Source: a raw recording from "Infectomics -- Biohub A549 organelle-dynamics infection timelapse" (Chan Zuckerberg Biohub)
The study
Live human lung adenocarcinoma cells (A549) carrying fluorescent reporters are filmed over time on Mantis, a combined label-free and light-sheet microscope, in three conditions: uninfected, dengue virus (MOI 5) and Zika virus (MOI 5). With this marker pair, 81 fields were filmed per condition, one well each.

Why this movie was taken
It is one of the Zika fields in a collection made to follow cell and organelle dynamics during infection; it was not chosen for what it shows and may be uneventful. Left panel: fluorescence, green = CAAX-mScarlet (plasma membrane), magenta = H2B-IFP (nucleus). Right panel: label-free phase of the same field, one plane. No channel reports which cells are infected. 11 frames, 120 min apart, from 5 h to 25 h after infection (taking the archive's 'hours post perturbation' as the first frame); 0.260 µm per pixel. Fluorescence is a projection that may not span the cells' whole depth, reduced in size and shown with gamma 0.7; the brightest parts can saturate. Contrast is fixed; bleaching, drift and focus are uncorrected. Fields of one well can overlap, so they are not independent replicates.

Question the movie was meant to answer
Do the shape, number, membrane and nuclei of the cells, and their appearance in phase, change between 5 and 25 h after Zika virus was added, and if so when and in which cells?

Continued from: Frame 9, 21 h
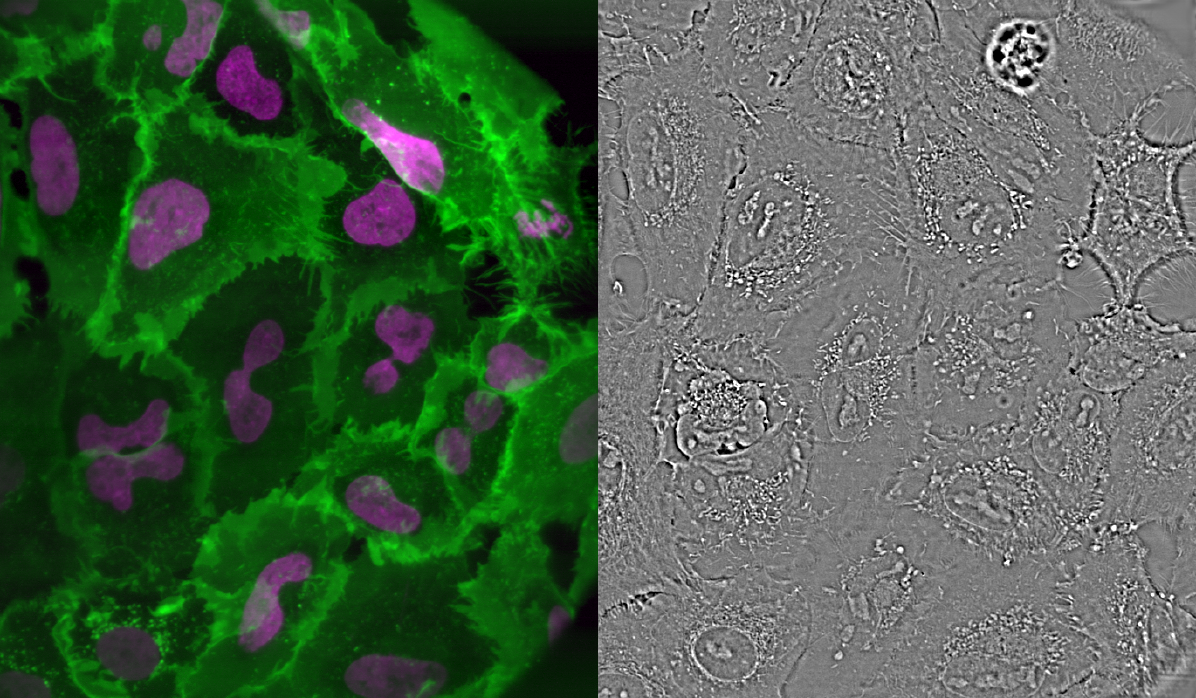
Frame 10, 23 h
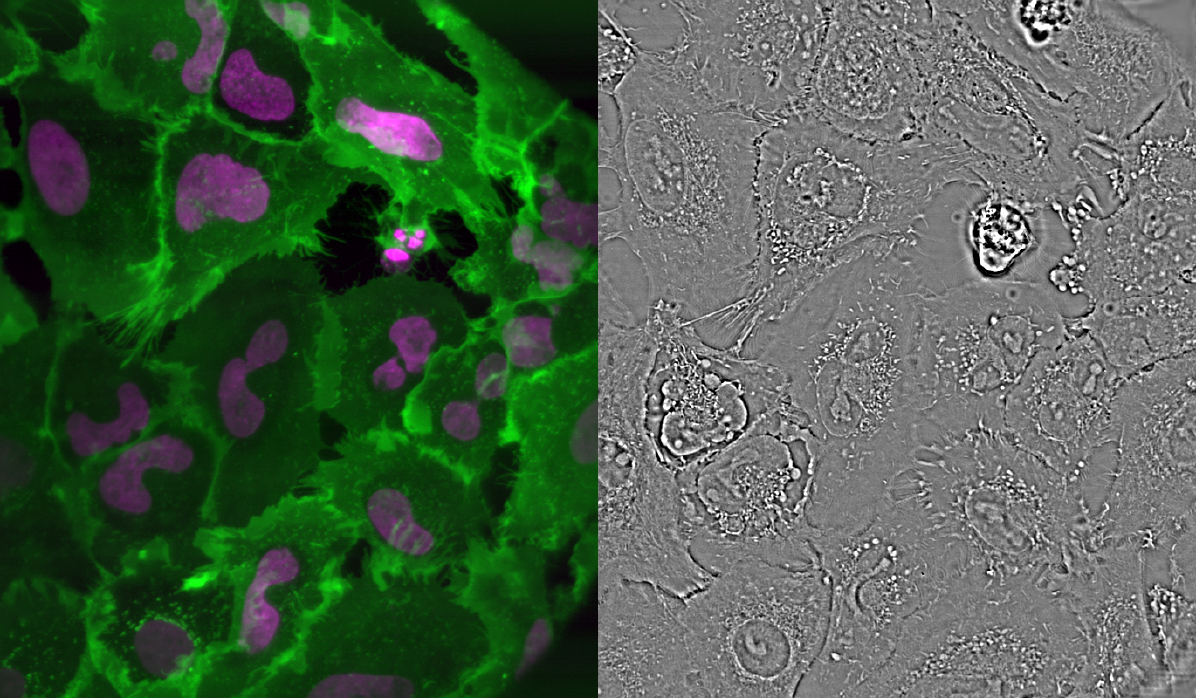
A cell has died, the clearest death so far. The cell below the brightest nucleus had a smooth interphase nucleus at 21 h. It is now a shrunken, refractile body with several very bright, compact H2B fragments, surrounded by bare ground and fine fibres from its former footprint. Chromatin condensation and fragmentation with shrinkage fit apoptosis, reached within two hours. Its phase appearance resembles the refractile body present since 15 h, supporting that one as an older corpse. Zika can trigger apoptosis in other work, but uninfected cells also die, so the cause is unproven. The brightest nucleus has become less wedge-shaped, perhaps because the collapsing neighbour released tension.

On the right, the mitotic cell has probably divided. Two flat, lobed nuclei now lie together at its site and the cells have respread over most of the openings. Their knobbly outlines suggest uneven nuclear reassembly. Bubbly CAAX membrane nearby could be blebs or dying-cell remnants.

In the lower-left pair, the upper cell now has a few round, clear bodies, about 3–5 µm, around the granular mass in its nuclear hollow, so early vacuolation is more likely; the largest clear shape is the crescent nucleus itself. Its partner shows clear spaces near its margin, either vacuoles or gaps left by retraction.

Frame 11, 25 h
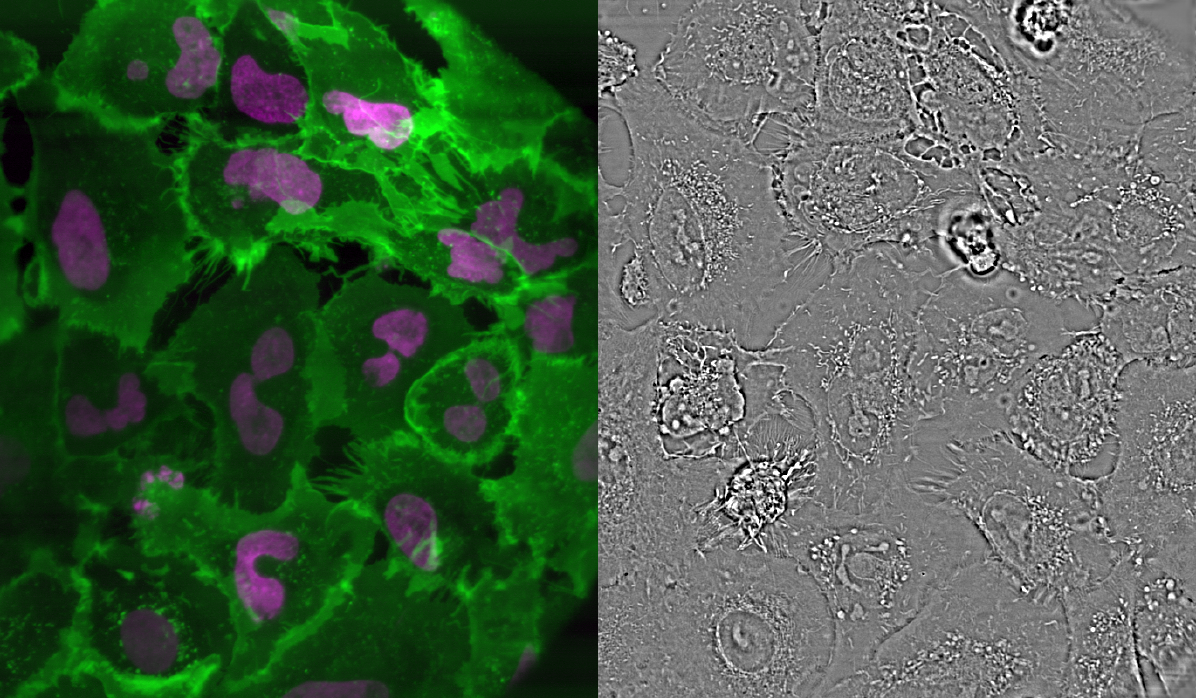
Another cell has died, and it is the lower cell of the lower-left pair. It is now a shrunken, dark phase body tethered by retraction fibres, and its crescent nucleus has broken into small H2B fragments, consistent with apoptosis. Its upper partner keeps a crescent nucleus but has contracted and crumpled, with round clear bodies less distinct. Vacuoles accompany death in Zika-infected neural progenitors elsewhere [PMC7697661], but stress unrelated to virus could do the same.

Neighbours have crawled over much of the bare ground around the cell that died by 23 h. Its refractile remains persist in phase while its bright H2B fragments have almost gone, probably because the corpse lifted out of the imaged depth or its chromatin degraded. Around the brightest nucleus, cell borders have opened into a chain of small chambers with CAAX folds and strands, so adhesion is loosening there.

On the right, a sharp CAAX line now separates the two lobed nuclei, as expected for daughters that have completed division. Below them, a granular, contracting cell encloses two uncondensed bodies within one CAAX border; since this nucleus was single and waisted at 19 h, it has probably split or nearly split rather than divided. Damage is thus clearest at 23–25 h, in a minority of cells.

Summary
A549 cells keep a sheet together by balancing protrusion, contraction and adhesion while they grow and divide. From 5 to 17 h they stayed flat and motile, with CAAX-mScarlet marking ruffles, lamellae and retraction fibres as crawling cells sealed the central gap. Division continued throughout: paired H2B-IFP nuclei imply unseen divisions by 7, 9 and 13 h, and cells were caught in late anaphase at 15 h, prophase or prometaphase at 17 h and prometaphase at 21 h, each followed by two flat nuclei.

Nuclei were increasingly bent around juxtanuclear granules and CAAX puncta, and from 17 to 21 h several became constricted. One cell probably died by 15 h, when a bright nucleus was replaced by a refractile body. Another had died with fragmented chromatin by 23 h, and a third, in the lower-left pair, by 25 h. Retraction on the right at 21 h was largely mitotic. Most cells remained attached, with intact nuclei.

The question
Partly. Shape, membrane, nuclei and phase appearance all changed, but crawling and division explain much of it. Nuclear shape changed most: none of 13 whole nuclei was deeply concave at 5 h, and at least five single nuclei were at 25 h, in recent daughters where their origin could be followed. In three fields of one uninfected well such single nuclei were uncommon at 25 h, while another Zika field also had several. Zika's compact perinuclear viroplasm bends nuclei into a bean shape in astrocytoma cells by 24 h [PMC8699624], so infection is a plausible cause, not a shown one. Division and occasional death also occurred without virus. Cells crossing the field edge prevent a growth rate, and with one well per condition and no infection marker nothing can be assigned to Zika.

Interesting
1. Both probable daughters of the 9 h division keep two lobes joined by narrow necks from 21 to 25 h, and a daughter of the 15 h mitosis appears split within one cell. Zika replication vesicles gather on one side of A549 nuclei within vimentin and microtubule cages [PMC13288479] and could squeeze them, as could weak lamina or ordinary tension. The shape is well supported, the cause is not. Lamin, vimentin and viral NS3 staining, matched with uninfected fields, would test it.

2. Two sister nuclei born by 7 h stay linked by a thin H2B thread from 9 to 25 h, stretching to about 30 µm. A small round H2B body beside an upper-edge nucleus after the 17 h mitosis may be a micronucleus, and the 21 h mitosis gave lobed nuclei. Segregation errors are common in tumour cells, and an uninfected field also shows a tailed and a budded nucleus, so a viral effect is a guess. Counting bridges and micronuclei across conditions, with lamin and cGAS labels, would decide.

3. The lower-left cells, probably sisters, both contracted and perhaps vacuolated, but only one died by 25 h. They may share an infection or stress state yet differ in death timing. Sisterhood is likely, the shared state a guess. Faster imaging with ER, viral RNA and caspase reporters would test it.

